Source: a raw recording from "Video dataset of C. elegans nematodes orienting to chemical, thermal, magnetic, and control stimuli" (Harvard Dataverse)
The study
The authors film groups of wild-type (N2) day-1 adult C. elegans on agar in chemical, thermal or magnetic gradients and in matched controls, to compare how worms migrate in each.

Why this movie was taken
It is one of several repeat assays in the chemical condition, recorded for tracking worm positions. Nominally 20-30 worms were placed in a droplet at the centre of a 10 cm square of agar; they can crawl away only once it is absorbed, at an unrecorded time. The attractant diacetyl (0.1%) was painted along one plate edge, out of view, 25 min earlier; its direction in the image is unknown. There is no fluorescent marker: worms are small bright curves in greyscale. Only the central ~36 mm is seen (about 56 µm/pixel, inferred). There are 119 frames instead of the usual 360, for an unknown reason; at an assumed 5 s step they span about 10 min. No timestamps. Body undulations are not resolved, worms merge in clumps and may leave or re-enter the view. Background subtraction dims stationary worms and leaves dark halos. Fixed lines and dark marks are taken to be plate features, reflections or pen marks of unknown meaning.

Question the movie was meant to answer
How do the worms' positions change over time in a diacetyl gradient, and is there any shared direction of movement?

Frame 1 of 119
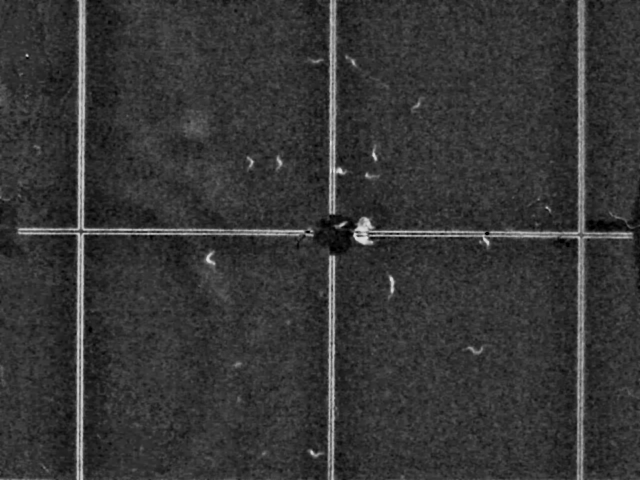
These are day-1 adult *C. elegans*, each about 1 mm long, crawling on agar by dorsoventral body waves. Diacetyl is volatile; in other work it is sensed mainly by the paired AWA neurons in the head, through the receptor ODR-10. AWA responds to rises in odour as the worm moves, and downstream interneurons such as AIA, AIY and AIB lengthen runs when odour increases, favour reversals and sharp turns when it falls, and bend runs gradually toward the source. Attraction is therefore a biased search, and the assay asks whether it becomes a shared drift across a population whose source lies out of view.

The worms have already begun dispersing, so the droplet must have released at least some of them before filming. About a dozen separate curved bodies lie on several sides of the centre, the farthest roughly 12 mm away, which would probably take a minute or more at ordinary crawling speeds. A bright mass beside the central dark mark is probably several worms still clumped near the release point, although residue could contribute. Somewhat more worms lie on one side of the horizontal line, but the numbers are too small to call a bias, and one frame cannot reveal headings or an odour response.

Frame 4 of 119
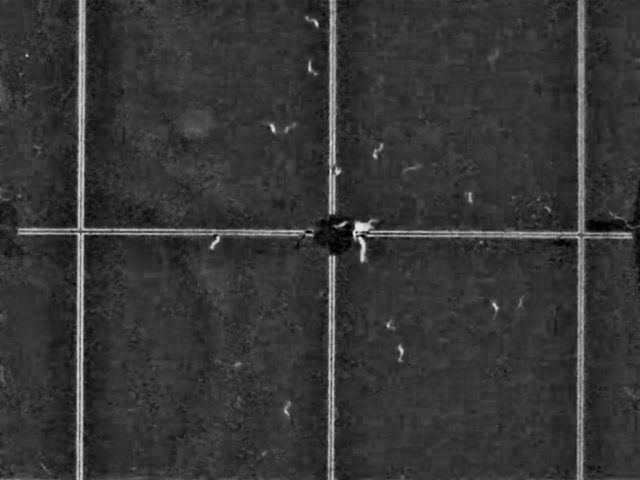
The worms are making runs broken by occasional turns, as expected of a biased random search. Over about 15 s (assumed timing), one worm far from the centre and two that left the release area together travel roughly 3 to 4 mm, or 0.2 to 0.25 mm/s, normal for adults crawling forward on bare agar. AVB and the B-type motor neurons drive such runs. A worm some 6 to 7 mm across the centre from the clump advances to the horizontal line, then drops back, probably a reversal, which usually involves AVA and A-type motor neurons.

The clump changes shape and extends a worm-length projection, so it does contain live worms, probably one or more leaving. Several dispersed worms progress toward the side of the horizontal line that was already more populated, including some from the opposite half, but the two travelling together go the other way. This hints at a shared heading, though 15 s of persistent runs could produce it without odour guidance.

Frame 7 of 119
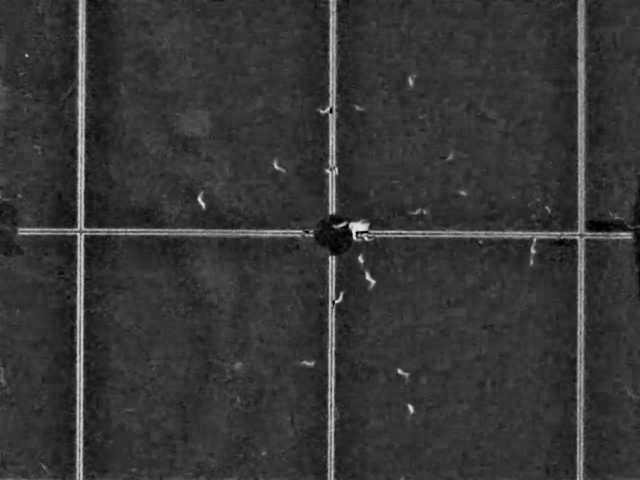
The release clump is shedding worms. The projection seen earlier separates, and three worms fan out into the less populated half, confirming that it was live animals leaving. At least one more departs on the other side. Late leavers start their search on a different clock, so worms are at several stages of dispersal, while the remaining bright mass could still hold more animals.

The hint of a shared heading weakens. The pair near the far vertical line and the worm that crosses the horizontal line still move toward the more populated half, and one animal leaves the view beyond it. The other pair keeps going the opposite way, about 3 mm in 15 s, and two worms in the populated half head back toward the centre, one then stalling in a probable turn or reversal. Such long runs in opposing directions suggest locomotor persistence more than a steep odour bias; a weak one, through AWA, would show only over many turns.

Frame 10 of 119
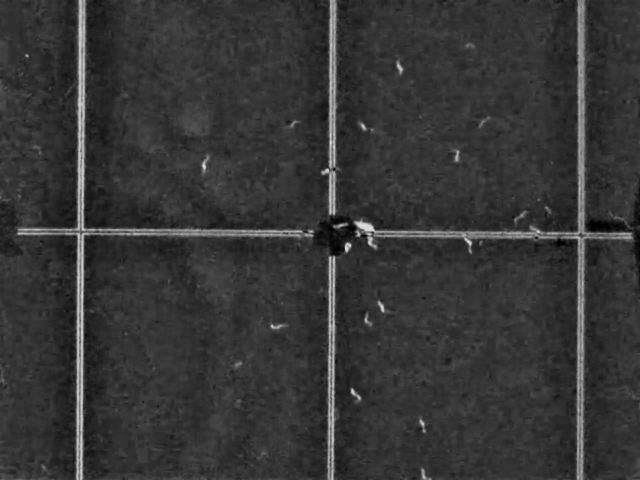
The population keeps spreading in both halves, and a weak lateral component now appears in it. The pair heading away from the more populated half covers another 3 to 4 mm, and the leader reaches the edge of view. Worms in the opposite half mostly continue outward, and one beyond the clump crosses the horizontal line the other way. Along that line, however, most trackable worms gain ground toward the clump's side of centre. Two of them start on the other side of the central vertical line, cross it and keep going, and a third curves toward it. One worm clearly runs the opposite way.

If odour contributes, AWA-driven steering could produce such curving, but 15 s is too short to separate it from persistence and chance turns. The greater number of worms on that side partly reflects where the clump lies.

The clump is still releasing worms: two lie at its edge, one folded into a loop, possibly an omega turn, a sharp reorientation usually shaped by RIV and SMD neurons.

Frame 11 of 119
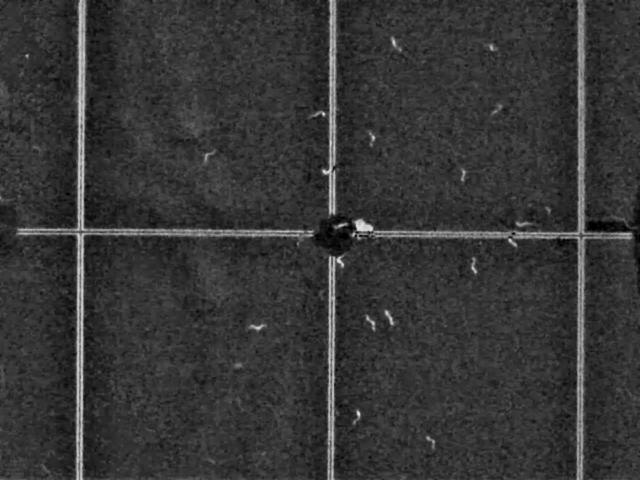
A worm appears to finish a sharp reorientation and start a run. The looped animal beside the central mark is gone, and an opened, S-bent worm lies just under 1 mm farther out. This supports the suggested omega turn, in which the body bends deeply before forward crawling resumes, although the loop's completion fell between frames. The other worm at the clump's edge has no clear successor outside, so it may have been drawn back into the now more compact clump, or the two could be confused.

Many dispersed animals keep their earlier headings, covering about 1 to 1.3 mm in 5 s, or 0.2 to 0.26 mm/s. Others barely shift: one on the central vertical line changes posture in place, probably pausing or turning.

The lateral drift persists only weakly: more worms gain ground toward the clump's side than lose it, but many gains are within a body bend, and two clear runs go the opposite way. One interval of persistent runs still cannot reveal AWA-guided steering.

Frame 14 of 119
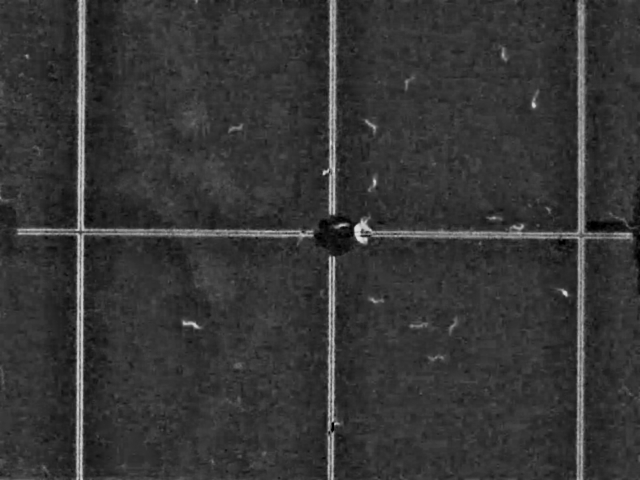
The lateral drift toward the clump's side of centre now strengthens: over about 15 s, roughly eight or nine trackable worms gain ground that way and only about three lose it, including one sustained run of almost 4 mm in the opposite direction. The post-omega worm supports completion of its turn: it leaves the centre, lengthens its steps from about 0.7 to 1.4 mm per frame and curves toward that side. Such bending could be AWA-guided steering, in which interneurons such as AIY bias head-bending motor neurons, but spontaneous curvature would look similar.

The earlier hint of movement into the more populated half weakens further, as several of its worms crawl back toward the horizontal line. One crosses that line and returns, probably by reversing, while a worm on the central vertical line stays put. The clump grows thin projections, probably worms starting to leave, and one distant worm exits the view, so any drift measured here comes from a changing population.

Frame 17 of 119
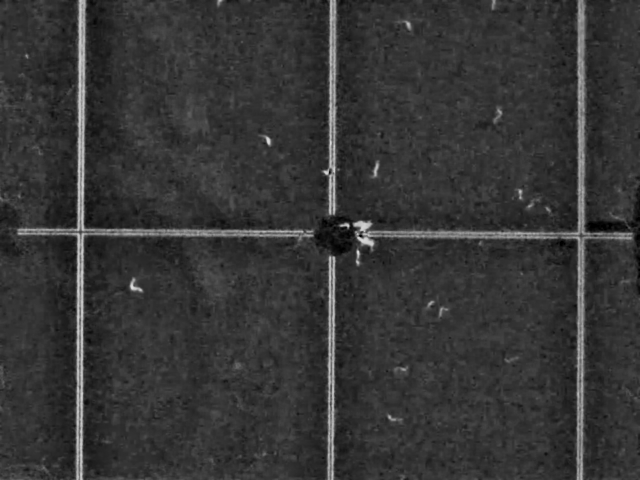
The release clump is breaking up. It splits into two lobes, and a slender body about one worm long extends and largely separates into the half where the other late leavers fanned out, so the projections were worms departing and at least a few animals have yet to start searching. Beside it, the short body that has lain on the central mark from the start bends into a hook, so it is a live worm that is hardly travelling.

The lateral drift toward the clump's side persists but does not strengthen. About seven trackable worms gain ground that way. Two cover roughly 3 and 4 mm in 15 s, one of them starting from the central vertical line, and another turns from its lateral run toward the centre. Against them, one worm extends its opposing run by nearly 4 mm, ending strongly bent, and another goes about 3 mm the same way. Sustained runs in both directions suggest that any AWA-driven bias is weak beside locomotor persistence.

Two worms converge above the clump until only one body is distinguishable, probably overlapping. The animal beside the central vertical line remains nearly stationary, and another reaches the edge of view.

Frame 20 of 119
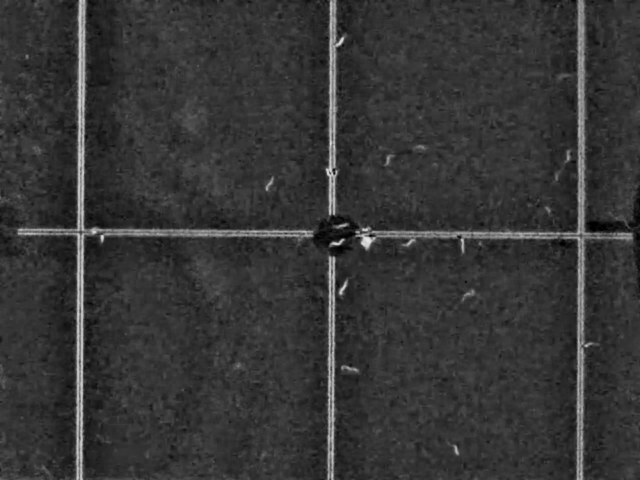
The release clump is loosening, with worms leaving in several directions. One crawls about 2 mm into the half where earlier leavers fanned out, another sets off along the horizontal line on the clump's side, and a third has crawled onto the central mark, opposite the drift, where it lies beside the worm that has been resting there. The remaining mass is smaller. Two worms separate above the clump, confirming the earlier overlap.

Lateral drift toward the clump's side continues: about nine dispersed worms gain ground that way, several by 3.4 to 4.5 mm in 15 s (assumed timing), while three run clearly the other way. But nearly all the gainers started on that side, so outward dispersal alone could produce much of it. On the opposite side, one worm heads mainly toward the horizontal line and the other keeps running away. AWA-guided steering therefore remains possible but unsupported; worms turning back from the opposite side would be better evidence. The worm on the central vertical line changes posture without travelling.

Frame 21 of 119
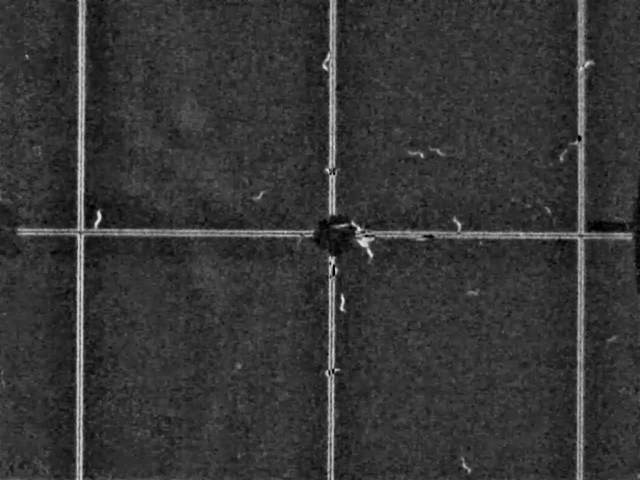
The release clump is sending out more worms. A new body, about one worm-length of it visible, juts into the half where earlier leavers fanned out, and another projects toward the opposite half. Neither has separated. Of the two bodies on the central mark, the recent arrival has gone, and a worm now on the central vertical line about 1.5 mm away is probably that animal. The other, which flexed earlier without leaving its place, has not shifted and is probably a resting worm.

Lateral drift does not become more convincing. Six or so worms gain about 0.6 to 1.6 mm toward the clump's side, but all started there, so persistent outward runs explain them. Against them, two worms from that side turn up on the central vertical line, one just across it, and a third keeps moving away. If AWA were reporting a useful odour rise, these opposing runs should be cut short by turns; one 5 s step cannot test that. The worm paused on the vertical line still has not moved.

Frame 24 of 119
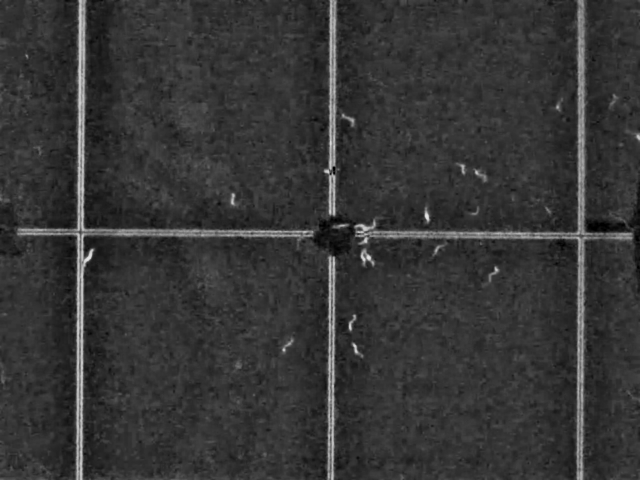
The first opposing runs bend back toward the clump's side, the kind of evidence odour guidance needs. Two worms at the central vertical line, probably those that had strayed there, each cover about 3 to 3.5 mm in 15 s, converging on the centre from opposite halves and ending about 1 mm inside that side. AWA-driven steering could cause such curves, but the lateral gains are small. Against them, the worm that left the central mark runs obliquely for about 5 mm and ends nearly 3 mm farther into the opposite side, two others there drift farther out, and one on the clump's side probably curves back toward the centre. Population-wide guidance stays unproven.

The clump keeps fragmenting. The animal that jutted out has separated and curved along the clump's side, and at least three more bodies are now distinguishable in what remains. Two worms below the centre meet, briefly touch and pass, so contact does not hold them together. The worm resting on the mark keeps its place and posture while its neighbours leave.

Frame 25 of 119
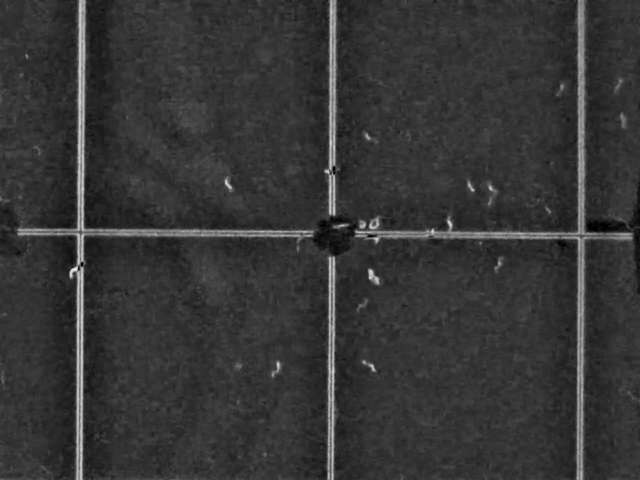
Worms in the release clump are probably reorienting before they set off. Two compact rings appear where an S-shaped strand lay one frame earlier, each small enough to be a single coiled body. Deep bends like these fit omega turns, though overlapping worms would look similar. Beside them, two worms leave almost side by side and advance about 1 mm into the half taken by earlier leavers, so the clump keeps shrinking.

The two worms that bent back continue: the one above gains about 1.2 mm toward the clump's side, the one below only about 0.5 mm while approaching the centre. This modestly extends the evidence for steering, but spontaneous curvature would do the same over 5 s. Against them, two animals run about 0.7 mm farther into the opposite side, one crossing the far vertical line, and a worm near the edge of view on the clump's side turns inward. Opposing headings therefore persist, and no shared AWA-guided drift emerges.

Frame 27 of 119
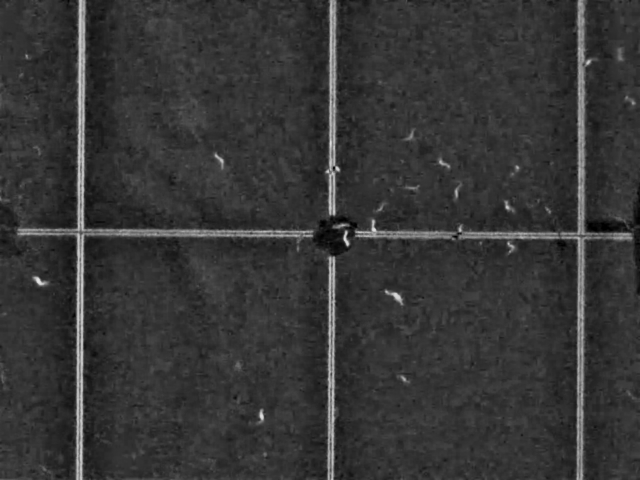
The release clump has now dispersed into individuals. The two coiled worms have opened and left, and no unresolved mass remains beside the mark. Two extended bodies first appear just beyond the former rings, then one covers nearly 3 mm in 10 s (assumed timing) and the other about 1.5 mm. This supports deep single-worm bends, probably omega turns, rather than overlap, and both exits lead into the more populated half on the clump's side. One worm now lies bent across the central mark, probably having strayed back.

The pair travelling together meets: one animal loops around the other, then they overlap as one thick body and keep advancing.

The worm above that had bent back gains another 2.3 mm toward the clump's side, so that reorientation is sustained, as AWA-guided steering could produce. The lower one can no longer be followed. Yet all three opposite-side runners continue outward, two mostly lengthwise, and one clump-side worm returns toward the centre, so shared guidance remains unproven.

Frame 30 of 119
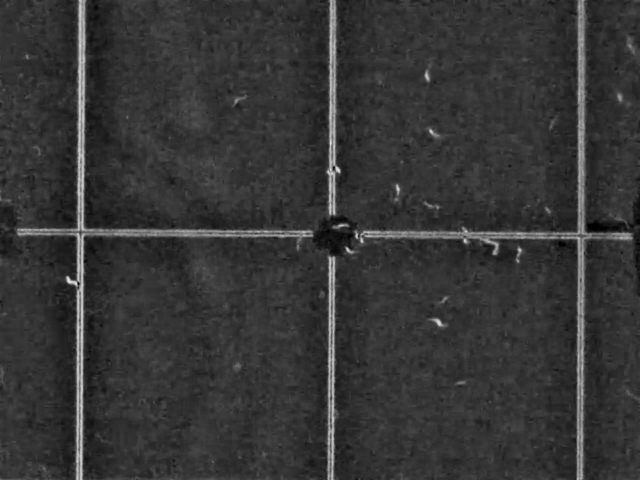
The first opposite-side runners now turn back, which the earlier notes were waiting for. The worm beyond the far vertical line reverses its direction of travel, gains nearly 2 mm toward the clump's side in 10 s, then stalls at the line. The upper one curves the same way, gaining about 1 mm while still moving away from the horizontal line. The third runs straight out of view. If these animals had been moving down a gradient, falling AWA input could have promoted such turns through AIB, but random reorientation predicts them too.

On the clump's side, the overlapping pair separates and both worms continue that way, about 2.5 mm in 15 s, while a lower neighbour gains about 3 mm. Yet several worms above them bend inward or run mainly lengthwise, and two linger at the central mark's edge, one apparently having returned there. Lateral drift gains some support from the turnbacks, but shared guidance remains unproven.

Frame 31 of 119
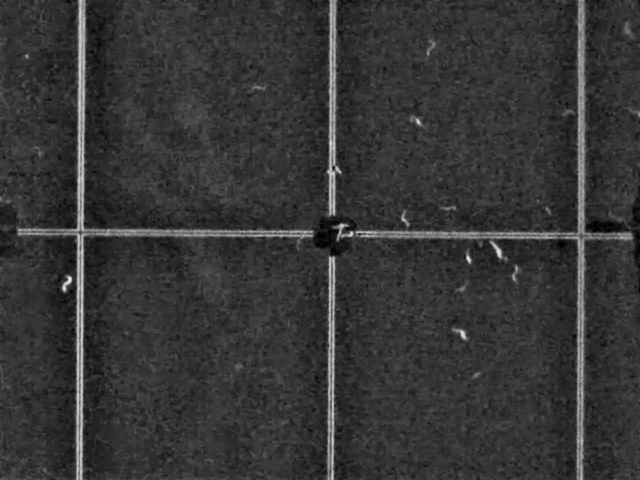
Worms are still being drawn back over the release site by their own undirected turns, while the best candidate for steering elsewhere continues. In about 5 s (assumed timing), the two animals lingering at the central mark's edge each crawl roughly 1 mm onto it, against the drift. One now touches the worm already resting there, which keeps its place, so contact does not rouse it.

The upper opposite-side worm extends its turn, gaining another 1.1 mm toward the clump's side, as sustained AWA-guided bending or a simple forward run could produce. The other turnback does not last: the worm at the far vertical line re-bends and slips slightly outward, weakening that case.

On the clump's side, several worms gain 0.8 to 1.3 mm, including both members of the pair that had overlapped, which keep to the lateral course while drawing apart. Two others beside the horizontal line do not: one runs about 1 mm lengthwise and its neighbour mainly changes posture. An upper worm runs inward. Mixed headings still resemble persistence with random reorientation.

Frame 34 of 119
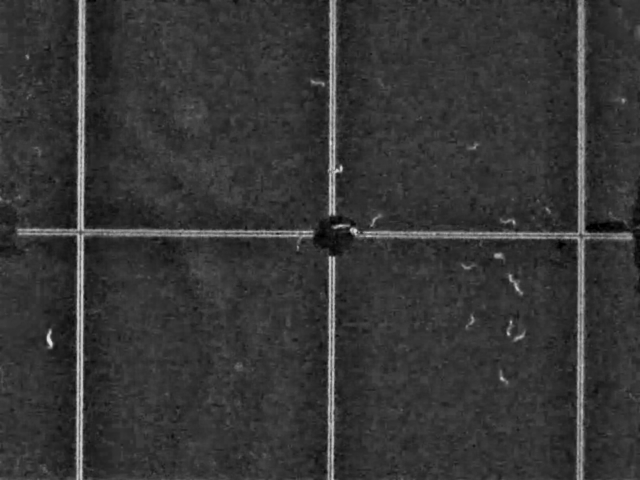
Lateral drift toward the clump's side is at its clearest so far. Over about 15 s (assumed timing), roughly nine worms gain 2 to 3.6 mm that way and none runs far in the opposite direction. The upper opposite-side worm sustains its turnback, covering over 3 mm and nearly reaching the central vertical line. The upper worm that was probably running inward barely advances at first, then redirects toward that side. If odour is rising along these headings, AWA and AIY could be prolonging the runs, though most gainers already lived on that side and chance turns can start equally long runs.

The other opposite-side turnback fails: that worm now runs about 3 mm lengthwise, slipping slightly outward. Two clump-side worms also travel purely lengthwise. Both animals on the central mark leave it, so their return was brief; one sets off while the other comes back to the edge and coils, perhaps in an omega turn. A crossing pair passes without changing course, again arguing against contact guidance.

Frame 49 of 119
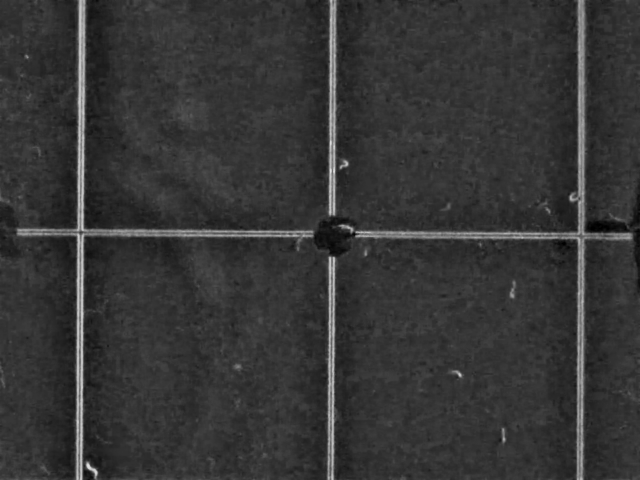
The strong lateral run becomes an exodus. Over about 75 s (assumed timing), about six worms on the clump's side pass beyond the far vertical line and disappear at the view edge, helping cut the visible population from about fifteen to about nine. The departures are not all lateral: at least three more worms leave lengthwise, all through the half that began less populated. AWA-driven suppression of turning could sustain such runs, but these animals were already nearest those edges, and their exit leaves behind a sample enriched in turners.

The best evidence for guidance comes from the opposite side. The worm whose turnback had failed reaches the view edge, then probably the same animal comes back in, gaining nearly 5 mm in 25 s. The upper returner crosses the central vertical line, touches the lingering worm there, and one of them continues across. The other stays within about a body length, so it contributes little to the drift.

Two worms leave the central mark onto the clump's side, but one apparently loops back. Lower down, another heads inward. Shared drift is better supported, yet not proven odour-guided.

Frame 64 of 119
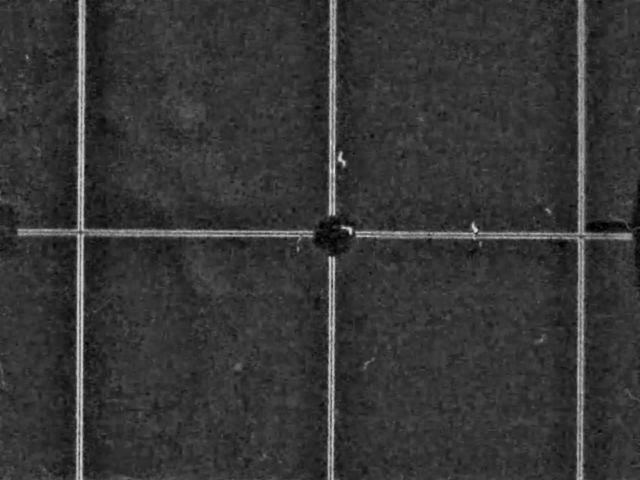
The remaining worms now mostly search locally, as expected if straight runners have already left. Over about 75 s (assumed timing), one worm on the clump's side crosses the horizontal line, bends back outward and then returns to it: probably the same animal throughout, it covers around 10 mm but ends only about 2 mm from its start. Another leaves the central mark's edge, swings back almost to the central vertical line, heads outward again and then turns lengthwise, with almost no net lateral gain. Such paths need repeated reorientations, through reversal circuits or steep head bends, and show no sustained AWA-driven bias.

Exits still fit the drift only partly: two worms pass the far vertical line and disappear beyond it, one of them after bending tightly beside the line, while two others leave lengthwise. A lower worm probably gains about 2 mm laterally while heading toward the horizontal line. The returner on the opposite side vanishes near the edge within 10 s, so its comeback is weaker evidence than suggested. The lingering worm only changes posture. With about five bodies left, the visible sample cannot establish shared guidance.

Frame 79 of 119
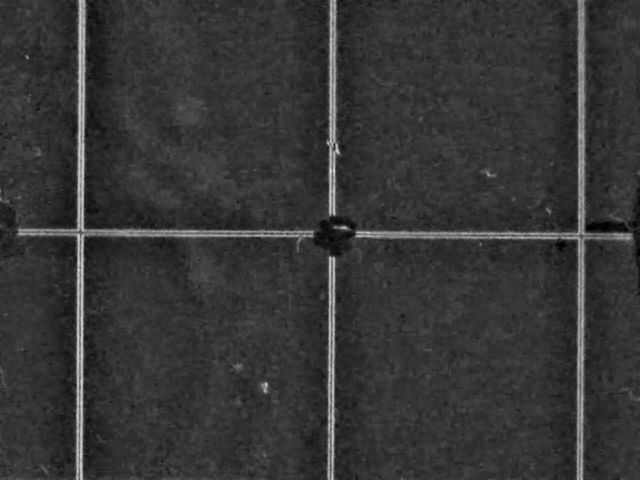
Local search by the stragglers continues, with no common heading. Over about 75 s (assumed timing), the clump-side worm at the horizontal line leaves it, loops back, drifts about 3 mm inward, then turns and runs some 4 mm outward. It crawls roughly 13 mm but gains under 1 mm laterally. That last turn could be AWA-guided, yet the same animal had just run the wrong way at length.

The lower worm is clear counterevidence: it crosses the central vertical line against the drift, swings back to it, follows it lengthwise, then turns away again, ending about 4 mm into the opposite side. There it becomes compact, perhaps starting a deep turn. Only one worm runs out past the far vertical line, covering about 3.5 mm in 15 s and reaching the view edge; probably the same animal then comes about 2 mm back in before it is lost, so even this exit is not one straight departure.

The lingering worm creeps almost 1 mm onto the vertical line, so it can move but hardly travels. The worm on the central mark gradually straightens in place, another sign of movement without progress. With about four candidates left, position mostly reflects who stayed.

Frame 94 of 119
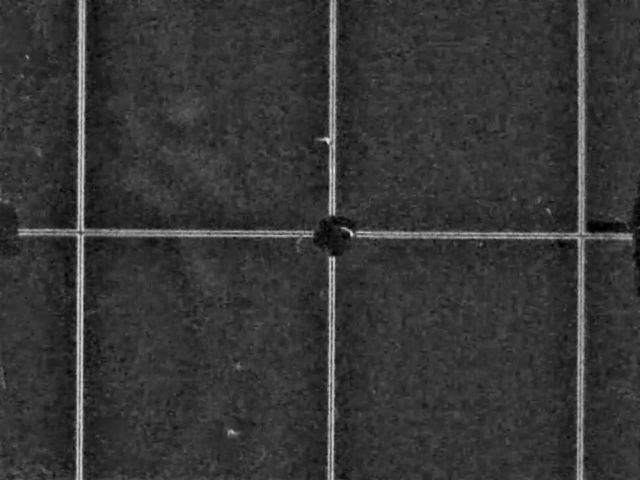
The last few animals now behave in two ways, roaming or dwelling, and each roamer takes its own heading. The clump-side worm sustains its outward turn: over about 50 s (assumed timing) it runs obliquely to the horizontal line, gaining over 4 mm laterally, then crosses the far vertical line and is lost. Prolonged AWA input could suppress turning on such a run, but its earlier inward run makes chance equally plausible. The compact lower worm opens and runs about 3 mm in 10 s, mostly lengthwise, which fits a deep turn ending. It leaves view; probably the same animal reappears at that edge, leaves again and comes back, more than 3 mm farther into the opposite side than where it first left.

The lingering worm creeps about half a millimetre, from straddling the central vertical line to lying mostly on the opposite side. The worm on the central mark bends, straightens partly and bends again, shifting toward the mark's edge, so it stays active without leaving. With three candidates left, no shared drift can be tested.

